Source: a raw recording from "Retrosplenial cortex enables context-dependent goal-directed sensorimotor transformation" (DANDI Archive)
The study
Thirsty head-fixed mice learn to lick for water within 1 s of a 3 ms deflection of one whisker, but only during one of two background noises, which alternate every 20 trials. Licking after a tone is always rewarded. The authors ask how context changes cortical activity between sensation and movement.

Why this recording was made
One of many sessions imaging the left dorsal cortex through the cleared skull; not chosen for what it shows. Awake female mouse PB177, jRGECO1a (mouse line inferred): brighter means more neuronal population calcium, but blood volume and movement also alter brightness. One dF/F panel, black -3.5% to white +7.6%, with each pixel's 25th percentile in the clip subtracted; no haemodynamic, motion or bleaching correction. Single cells are not resolved. Anterior right, lateral up, midline along the bottom; top right corner outside the brain. Approximate atlas positions (% from left, % from top): whisker S1 36,42; whisker S2 34,26; tongue/jaw M1 74,52; whisker M1/M2 70,81; retrosplenial 43,90. 200 frames, 0-29.85 s, each averaging 15 raw frames (0.15 s). Pink noise (whisker unrewarded): whisker deflections at 2.9, 20.8 and 29.3 s, no-stimulus trial at 11.1 s, no lick responses; other movements unlisted.

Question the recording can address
Does cortical brightness change around whisker deflections in the unrewarded context, where and when, and how does this compare with times without a stimulus?

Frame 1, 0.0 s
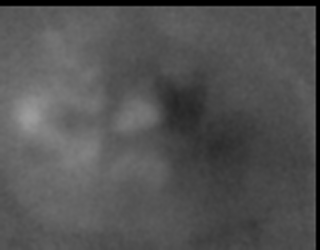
The dorsal cortex of an awake mouse is at work here, viewed through the skull as pooled calcium signals from excitable neurons and their processes. From other work, a whisker deflection drives trigeminal and thalamic neurons, which excite whisker S1 and S2. These areas project to whisker motor cortex, and activity can spread on to tongue/jaw M1 when the animal licks. jRGECO1a brightens as calcium enters active neurons. In Thy1 reporter mice its signal halves about 0.11-0.18 s after a response peak (PMC6181368), roughly one frame here, so it blurs spikes but can follow a sudden stop in firing. The experiment asks how far a brief touch travels through this network when pink noise tells the mouse that licking to it brings no water.

The first deflection is 2.9 s away, so the present pattern is ongoing activity, not an evoked response. It is already uneven: posterior cortex, probably visual areas, holds the strongest focus, and a weaker patch lies just anterior to the whisker S1 centre. Cortex between S1 and tongue/jaw M1, around the tongue/jaw S1 position, sits below its own clip baseline. Those neurons may be relatively quiet, but local blood volume could also darken them. Such spontaneous structure means a touch response must be judged by its timing and location, not by brightness alone.

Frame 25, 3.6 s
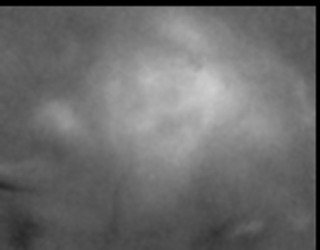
Whisker S1 probably received the touch volley: a compact focus forms at its atlas centre at 3.0 s, in the first 0.1-0.25 s after the deflection, where signal stood near baseline at 2.7 s. That place and timing fit thalamic input exciting local barrel cortex neurons. S2 and a more lateral, possibly auditory, patch rise less at the same time, and whisker M1/M2 shows no distinct focus. By 3.15 s activity extends anteromedially from S1 into probable limb cortex, which could be intracortical spread or the start of a body movement.

A larger event started before the touch. By 2.4 s, lateral sensorimotor cortex, earlier below baseline, had brightened along with cortex near tongue/jaw M1, so the deflection cannot have started it. Spontaneous whisking, facial movement or arousal are plausible drivers. The posterior focus also predates the stimulus.

By 3.6 s, the S1 focus has merged into brightness covering S1 and lateral sensorimotor cortex. This could combine recurrent spread of the touch response with continuing behaviour-related activity; it has lasted several indicator half-lives, so leftover calcium from the first volley is not enough. New dark and bright streaks near the midline suggest tissue movement or vessel changes, so some brightness there may not be calcium. With no lick response, activity near tongue/jaw M1 need not mean licking.

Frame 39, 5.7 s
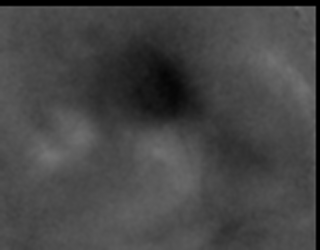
Cortical activity moves between areas well after the touch, so most of this interval looks internally or behaviourally driven. Lateral orofacial or forelimb sensorimotor cortex peaks at 4.3 s, with brightness reaching toward tongue/jaw M1. By 4.7 s the strongest focus lies just anterolateral to the whisker S1 centre; that site lights again at 5.25 s, and by 5.4 s the peak is in posterior, probably visual, cortex, which has been growing since 4.8 s. At 1.8 s after a 3 ms deflection, the focus near S1 is too late for the first touch volley; a new bout of whisking or spontaneous activity is likelier. The sequence could be a travelling wave or separate populations activated in turn.

By 5.7 s these foci have faded, and cortex anterior and lateral to whisker S1 has fallen well below baseline. Part of it was still active at 5.25 s, so the fall took only about 0.45 s. Its neurons probably went quiet together; increased blood volume, whose intrinsic signals lag by about a second in related recordings (PMC8285666), may deepen it. Medial cortex, dark at 4.7 s, brightens to 5.6 s, so the drop is not uniform. Whisker M1/M2 forms no clear focus.

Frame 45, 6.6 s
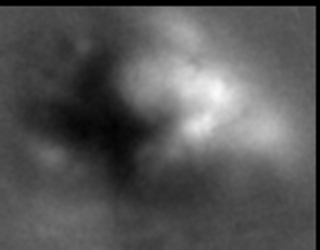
Neurons in orofacial or forelimb sensorimotor cortex probably fire together in a new bout, 3.7 s after the touch and with no stimulus. From 5.8 to 6.0 s, modest activity appears along an arc reaching cortex near tongue/jaw M1. By 6.2-6.3 s the strongest focus lies posterolateral to that arc, and at 6.6 s the frontal territory brightens sharply, around both tongue/jaw S1 and M1. This order does not fit a wave leaving whisker S1. Facial movement, grooming or out-of-task licking could recruit these areas.

The 6.2-6.3 s focus occupies cortex that was darkest at 5.7 s. Such quick reversal weakens blood volume as the main explanation for that drop, though new firing could mask it. The focus then collapses to baseline in one frame at 6.5 s while most of the cortex darkens, medial limb cortex reaching the display floor. That is near the fastest fall reported for the indicator, so the neurons probably stopped firing almost at once; the width of the darkening leaves room for a movement contribution.

At 6.6 s whisker S1 is below baseline, posterior activity has faded and whisker M1/M2 shows no focus. Strong frontal brightness therefore needs no whisker deflection.

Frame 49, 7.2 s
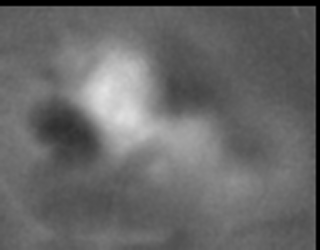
Neurons across whisker S1 and S2 probably become active together more than 4 s after the touch, so strong whisker-cortex brightness needs no deflection. Whisker S1 was below baseline at 6.6 s. Weak foci near it sharpen from 6.8 to 7.0 s, then merge by 7.2 s into one strong domain covering both atlas centres. The mouse's own whisking, or whiskers brushing something, could excite these reciprocally connected areas, as could spontaneous recurrent activity. The domain is larger than the compact focus after the deflection and builds over several frames, unlike a brief touch volley.

Frontal brightness around tongue/jaw S1 and M1 stays high until 6.9 s, then mostly disappears by 7.0 s as the dark medial cortex rebounds. A fast red indicator can follow an abrupt stop in firing at about this rate, so the orofacial population probably switched off as whisker cortex switched on, though movement may add to the contrast. By 7.2 s modest activity extends anteriorly from S1 into sensorimotor cortex, but whisker M1/M2 still has no distinct focus.

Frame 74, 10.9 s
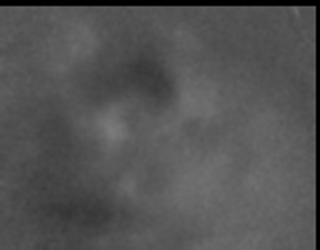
Active populations jump through sensorimotor cortex with no whisker deflection, and a touch-like focus appears in whisker S1 just before the no-stimulus trial. The S1-S2 domain has faded by 7.7 s; a new focus arises just anterior to S1 at 7.8 s. Frontolateral cortex near tongue/jaw S1 is active at 8.1 s, cortex anterior to S1 and a medial, probably limb, focus at 8.4 s, and frontolateral cortex again at 9.0 s. Such jumps suit changing whisker, limb and face movements better than one spreading wave.

At 8.7 s posterior and posteromedial cortex falls to the display floor for one frame, then brightens at 8.85 s. A brief shared pause in firing is likelier than blood volume, which changes more slowly, but movement is not excluded.

Cortex anterolateral to S1 peaks at 10.2 s as a posterior area darkens. At 10.65 s a compact focus fills whisker S1, together with medial posterior cortex. It rises within one frame at nearly the same place as the first touch response, so the mouse's own whisker movement or contact, or spontaneous input, can mimic a touch volley. By 10.9 s only a weak remnant is left, so the 11.1 s trial starts from low activity, unlike the first deflection.

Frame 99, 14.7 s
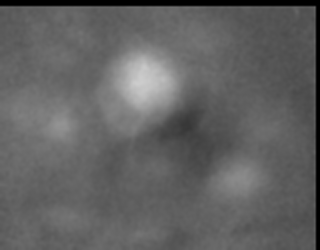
Sensory and motor cortex go through strong, shifting activity around the no-stimulus trial, so large signals here need no touch. Frontolateral cortex brightens at 11.25 s, just after the trial marker, while whisker S1 dims. At 11.6 s frontal and lateral sensorimotor cortex, including tongue/jaw M1, falls far below baseline as posterior cortex brightens. These neurons may have paused together, with movement possibly adding.

By 12.2-12.3 s whisker S1, cortex just anterior to it and a frontal patch are active, the middle one reaching display maximum. The frontal patch lies between whisker M1/M2 and anterolateral motor cortex, usually nearer the latter, which helps plan licking in related tasks (PMC8285666). It brightens with cortex anterior to S1 again at 13.5 and 14.7 s. Reciprocal connections or a shared input during self-generated face or whisker movement could couple them.

Between those, posteromedial cortex drops to the display floor for one frame at 13.2 s, probably too briefly for blood volume; a shared pause in firing is plausible. At 14.1 s the frontolateral territory, including tongue/jaw M1, brightens intensely while S1 dims. It is lost between 14.4 and 14.7 s, a rate the indicator can follow if these neurons stop firing.

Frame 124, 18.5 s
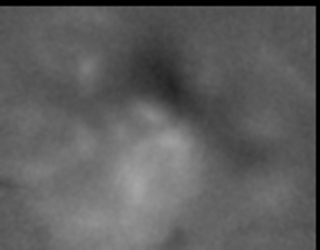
Sensorimotor populations keep switching between patterns with no whisker deflection, probably driven by self-generated movement. The foci anterolateral to whisker S1 and in frontal cortex fade by 15.3 s. Frontolateral cortex drops to the display floor at 15.6 s, then the pair returns at 15.9 s with the lateral focus at display maximum. This repeated pairing supports coupling or shared input. The frontal partner lies at anterolateral motor cortex, which points to face or mouth movement at least as much as to whisking.

By 16.5 s the peak has shifted into anterior orofacial or forelimb cortex, including tongue/jaw M1. That area dips below baseline at 16.8 s, while cortex posterior to it bursts to display maximum at 17.0 s, and is dark again at 17.2 s. Falling below baseline need not be an artefact, because baseline here is only the clip's lower quartile and these neurons may simply fire less; blood volume or movement could still deepen it. At 17.2 s cortex near S1 and a posterolateral, probably auditory, patch brighten.

Frontolateral activity returns weakly at 17.9 s. By 18.5 s medial, probably limb sensorimotor, cortex is active while the 15.9 s hotspot is dark. The network is still unsettled about 2 s before the next deflection.

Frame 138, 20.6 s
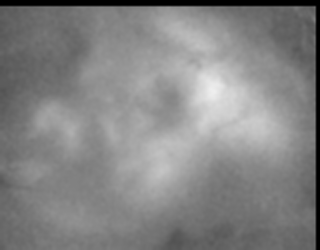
Neurons in frontolateral, probably orofacial or forelimb, sensorimotor cortex enter a sustained active state about 2 s before the next deflection. This territory was dark or neutral at 18.5 s, brightens by 18.8 s and then keeps its peak in nearly the same place, next to tongue/jaw S1, through 20.6 s, dipping at 19.2 and 20.1 s. Such persistence, unlike the earlier switching, suggests repeated firing during continuing face or forelimb movement, or prolonged arousal. The brightness reaches tongue/jaw M1, but out-of-task licking is only one possibility.

Medial, probably limb sensorimotor, cortex fades by 18.8 s, recovers at 19.2 s and forms a clear focus by 20.3-20.4 s. Its fade spans two frames, as expected if firing simply eases.

By 20.6 s activity is broadly raised, including posterior cortex. Whisker S1 and S2 have been climbing since 19.5 s along with the whole field, although neither S1 nor whisker M1/M2 holds a strong focus. The 20.8 s deflection therefore arrives, like the first, during ongoing frontolateral activity, which cannot be counted as touch-evoked, and on a rising S1 baseline.

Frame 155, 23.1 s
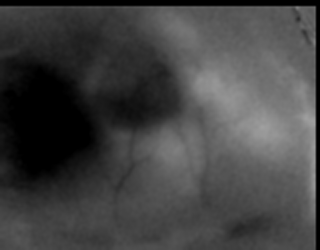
Whisker S1 and S2 probably received the second touch volley: small foci sharpen at both atlas centres by 20.9 s, within about 0.2 s of the deflection, and by 21.0 s a band joins them. S1 was already climbing with the whole field, so this response is less certain than the first. The strongest response saturates the display in medial, probably limb, sensorimotor cortex at 21.0-21.2 s. That focus was already present, so the touch may have added to ongoing activity or prompted a body movement. In a rewarded-context recording from this mouse, S1 also rose first after a deflection and limb cortex peaked later. Whisker M1/M2 gains no more than its surroundings.

The limb focus shrinks by 21.5 s, while cortex just anterior to S1, frontolateral cortex and a posterior, probably visual, patch stay bright. A dark region then develops anteromedial to S1 and reaches limb cortex by 22.6 s, as the posterior and frontolateral foci strengthen. Limb cortex recovers from 22.8 s, but posterior cortex plunges over 0.45 s, below the display floor by 23.1 s, and S1-S2 is dark. Neurons may have fallen silent together, as the indicator could follow that fall, but newly visible vessels suggest movement or blood-volume change contributes.

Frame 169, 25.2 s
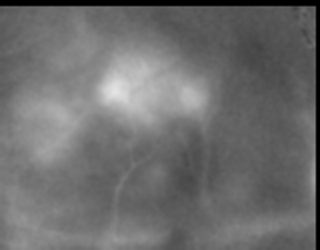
Whisker and neighbouring sensorimotor cortex recover from a deep trough and become strongly active about 4 s after the second touch, too late for its first volley. At 23.4 s the posterior trough joins a dark domain reaching anteriorly from near whisker S1. Most of it lifts by 24.1 s, leaving a thin bright rim along its medial and anterior edge, and activity is weak and diffuse at 24.4 s.

By 24.9 s lateral, probably orofacial or forelimb, cortex anterior to S1 is intensely active. By 25.2 s the peak lies just lateral to the whisker S1 centre, toward S2, with a second focus anteriorly and posterior, probably visual, cortex also raised. Self-generated whisking with face movement, or spontaneous recurrent excitation, could recruit these populations in turn.

Medial vessels switch from dark to bright over this interval, so blood volume or movement probably shaped the trough and its recovery. Tongue/jaw M1 and whisker M1/M2 form no strong focus.

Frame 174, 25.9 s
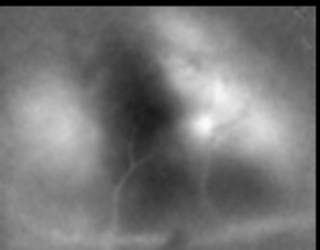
Neurons across frontolateral, probably orofacial and forelimb, sensorimotor cortex are recruited about 5 s after the second touch, while whisker cortex goes dark. The S1-S2 activity of 25.2 s collapses by 25.4 s, leaving weaker foci on its medial and anterior side. By 25.5 s, cortex just anterior to S1 and a frontal area reaching tongue/jaw M1 are both far below baseline. The fall beside S1 roughly halves the signal each frame, which the indicator can follow, so firing probably stopped there; movement or blood volume may add. The frontal area was already dimming at 25.4 s.

A weak focus appears lateral to the frontal trough at 25.6 s. By 25.8 s a long band brightens almost together along its length, and by 25.9 s it reaches tongue/jaw M1 and nearly saturates just posterior to it. Near-simultaneous onset favours shared drive, perhaps from face or forelimb movement, over slow spread from S1. Posterior, probably visual, cortex stays active throughout, so the dark domain is regional. Whisker M1/M2 stays near baseline, giving no sign of whisker motor recruitment.

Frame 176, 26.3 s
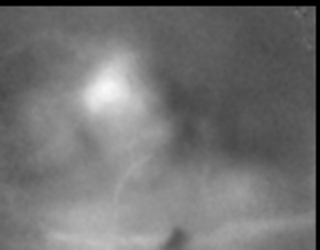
Whisker S1 and S2 probably become active together again about 5.4 s after the second touch, with no new deflection, as frontolateral cortex drops out. By 26.1 s a compact focus appears between the two atlas centres, where cortex was dark at 25.9 s. By 26.3 s it is stronger and wider, with a weaker extension medially and anteriorly through S1. Self-generated whisking or whisker contact could drive this, as could spontaneous recurrent excitation. Its compact start resembles the first touch response, so a small, fast S1 focus alone does not identify a touch.

The orofacial or forelimb band, including tongue/jaw M1, weakens while the whisker focus grows, then falls to about baseline by 26.3 s. A loss over two frames is what the indicator would show if those neurons stopped firing, so activity probably switched from face to whisker cortex.

Medial limb cortex brightens at 26.1 s, and by 26.3 s a modest, diffuse rise includes whisker M1/M2, which was near baseline at 25.9 s. That may reflect sensory-motor coupling, but similar brightening along the midline also fits a broad non-neuronal change.

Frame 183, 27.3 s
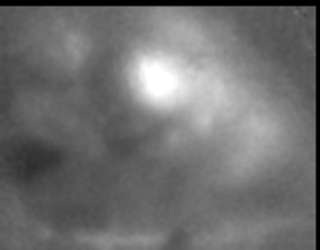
Neurons just anterolateral to whisker S1, probably representing the mouth, nose or forelimb, fire in an abrupt burst about 6.4 s after the second touch and 2 s before the third. A moderate focus slightly anterior to this site at 26.9 s fades to a weak patch by 27.0 s, yet one frame later the site saturates, with a tail toward tongue/jaw M1 that broadens by 27.3 s. Such sudden co-recruitment suggests shared drive from face or forelimb movement, although fast spread within 0.15 s could be missed. Whisker S1 and S2 stay dim, so this population does not need strong whisker-cortex activity at that moment.

Before the burst, the S1-S2 focus largely disappears by 26.4 s as the frontolateral band briefly returns, then activity becomes weak and patchy. That loss is about as fast as the indicator can report, so firing there probably ended abruptly. Posteromedial, possibly visual, cortex darkens by 27.3 s, while the diffuse rise at whisker M1/M2 fades without forming a focus.

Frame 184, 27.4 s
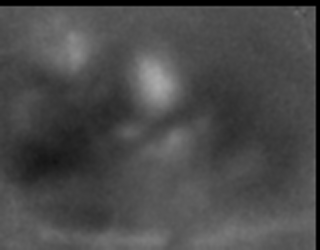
The burst anterolateral to whisker S1 pauses almost as abruptly as it began, probably as firing in this mouth, nose or forelimb population drops. Its saturated focus falls to moderate brightness in one 0.15 s frame but keeps its place, so the neurons there still hold residual calcium. The tail through frontolateral cortex, including tongue/jaw M1, drops below baseline in the same frame. That is slightly faster than reported indicator decay and most of the cortex dims with it, so a shared network pause, with some movement or blood-volume change, probably shaped this loss.

The depth of the drop varies by region. A posterolateral, probably auditory, patch nearly holds its level and a focus in medial, probably limb, cortex falls less than the tail, so both stand out mainly because their surroundings darken. The posterior trough deepens and extends toward whisker S1, which dims along with S2. In this frame the burst shows no spread into whisker cortex, and whisker M1/M2 forms no focus.

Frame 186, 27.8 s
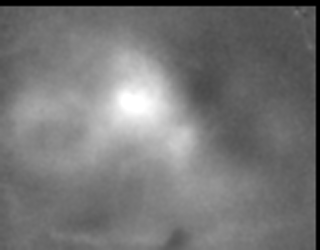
Neurons anterolateral to whisker S1 probably resume firing, and activity then moves posteromedially to the border of whisker S1, with no deflection for 7 s. The site saturates again at 27.6 s, strongest along its posteromedial edge. By 27.8 s the peak lies just anterior to the S1 centre, the lateral part has dimmed, and S1 itself is brighter than after either touch. The shift could be intracortical spread or sequential input from neighbouring face and whisker representations during movement.

Much of the cortex dimmed at 27.4 s and rebounds together now, so the burst was interrupted by a shared change, probably a brief network-wide pause, with movement or blood volume possibly exaggerating it.

The posterior trough retreats posteromedially, then mostly fills by 27.8 s, as medial, probably limb, cortex strengthens. Tongue/jaw M1 stays dim and whisker M1/M2 rises only diffusely, so strong activity beside S1 need not recruit either motor area strongly.

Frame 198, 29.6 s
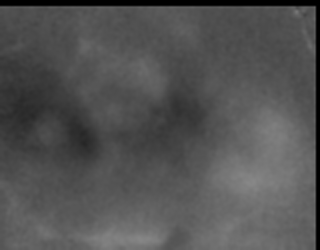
The third touch gives at most a small, brief response in whisker S1. At 29.4 s, 0.1-0.25 s after the deflection, S1 rises weakly around its centre and S2 less, and both are dim again by 29.6 s. That timing fits a touch volley, but equal rises are common without one. A stronger focus just anterolateral to S1 flares in the same frame and could account for some of the S1 signal. It had begun to form in the frame containing the touch, away from the S1 site lit by the first touch, and it has often been active with no stimulus. The posterior trough, already present at 29.25 s, could mask a small rise.

Before the touch, sensorimotor populations kept switching, probably with self-generated movement. A frontolateral band lights at 27.9 s, and the site anterolateral to S1 saturates at 28.2 s, is dark at 28.7 s while whisker S1 is bright, and is active again at 28.9 s with medial limb cortex and a frontal patch nearest anterolateral motor cortex.

That frontal patch persists, brightest at 29.4 s, and spreads diffusely by 29.6 s. It predates the touch, so it gives no clear evidence of touch-evoked motor recruitment. Across three touches, S1 signals are inconsistent and no larger than the ongoing fluctuations.

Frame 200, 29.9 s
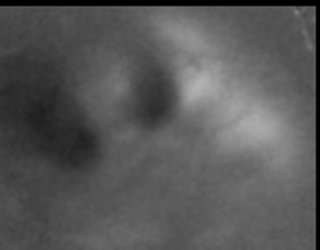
Neurons across frontolateral, probably orofacial and forelimb, sensorimotor cortex become active together about 0.4 s after the third touch. At 29.7 s a long band brightens along its whole length within one frame, reaching tongue/jaw M1, and by 29.9 s it has dimmed to two foci, the anterior one beside that area. Whisker S1 and S2 show only a weak patch, separated from the band by dark cortex just anterior to S1, and whisker M1/M2 forms no focus, so no spread from whisker cortex is visible.

The touch may have prompted a face movement, but similar bands arose at 25.8 and 27.9 s without one, and no lick response followed this trial. Self-generated movement is therefore at least as likely. The posterior trough deepens almost to the display floor at 29.7 s, then partly refills, so reduced firing, movement or blood volume there adds to the contrast.

Overall, whisker cortex probably responded to the first two touches and uncertainly to the third, while larger sensorimotor events occurred with and without stimuli. One clip cannot separate these causes or show the effect of context.

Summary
Whisker touch normally reaches whisker S1 and S2 through the brainstem and thalamus, and these areas can pass excitation to motor cortex. In this awake mouse, touch signals entered a cortex already switching between sensorimotor patterns, probably driven by self-generated movement and recurrent excitation. A compact S1 focus followed the first touch at 3.0 s, and S1-S2 foci followed the second at 20.9-21.0 s; the third gave only a small, ambiguous S1 rise at 29.4 s. Larger events needed no touch: S1 and S2 became active together at 7.2 and 26.3 s, frontolateral cortex including tongue/jaw M1 at 14.1 and 25.9 s, and a population anterolateral to S1 at 27.2-27.6 s. A compact S1 focus much like the first response appeared at 10.65 s with no touch. Posterior cortex fell to the display floor for one frame at 8.7 and 13.2 s and for longer from 23.1 s. jRGECO1a halves in about 0.11-0.18 s in Thy1 mice (PMC6181368), and a tdTomato control changed much more slowly, so most fast, local changes are probably neuronal. Vessels visible around 23-25 s show that blood volume or movement still contributes.

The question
Partly. Whisker cortex probably brightened within about 0.25 s of two of three unrewarded touches: S1, with a weaker S2 rise, at 3.0 s, then S1 and S2 at 20.9-21.0 s, on a baseline already climbing. Probable limb cortex brightened at 3.15 and 21.0 s, which could be spread or a touch-prompted movement. After the third touch, S1 rose weakly at 29.4 s beside a stronger anterolateral focus. Whisker M1/M2 formed no distinct touch-locked focus, and frontolateral activity was already present before the first two touches. After the no-stimulus marker (11.1 s), S1 dimmed at first, frontolateral cortex darkened at 11.6 s and S1 was active by 12.2 s. Touch-free S1 rises as large as the first touch response occurred several times. Three touches and one no-stimulus trial cannot give a reliable average, and without the rewarded context, no context effect can be tested.

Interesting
1. A similar frontolateral band, with dark cortex just anterior to S1, recurs at 14.4, 22.6-23.1, 25.9 and 29.9 s. It could be a network state tied to face or forelimb movement. I am fairly sure of the recurrence, unsure of the cause. Test: cluster patterns across sessions and align them to face and paw video.

2. The population anterolateral to S1 reaches display maximum at 12.3, 15.9, 27.2, 27.6 and 28.2 s, while S1 is dim at 27.3 s. At 12.3, 15.9 and 28.9 s a frontal patch near anterolateral motor cortex is active with it. It may encode mouth, nose or forelimb contact. The bursts are clear; their identity is a guess. Test: map it by touching these body parts, and record spikes there during movement.

3. Posterior cortex plunges to the display floor at 8.7, 13.2 and 23.1 s, and reverses within one frame the first two times. Those two are too quick for blood volume and may be brief shared pauses in firing; the longer third one is mixed with vessel changes. I am confident of the darkening, not of its cause. Test: image with a haemodynamic reference wavelength, motion tracking and simultaneous electrophysiology.

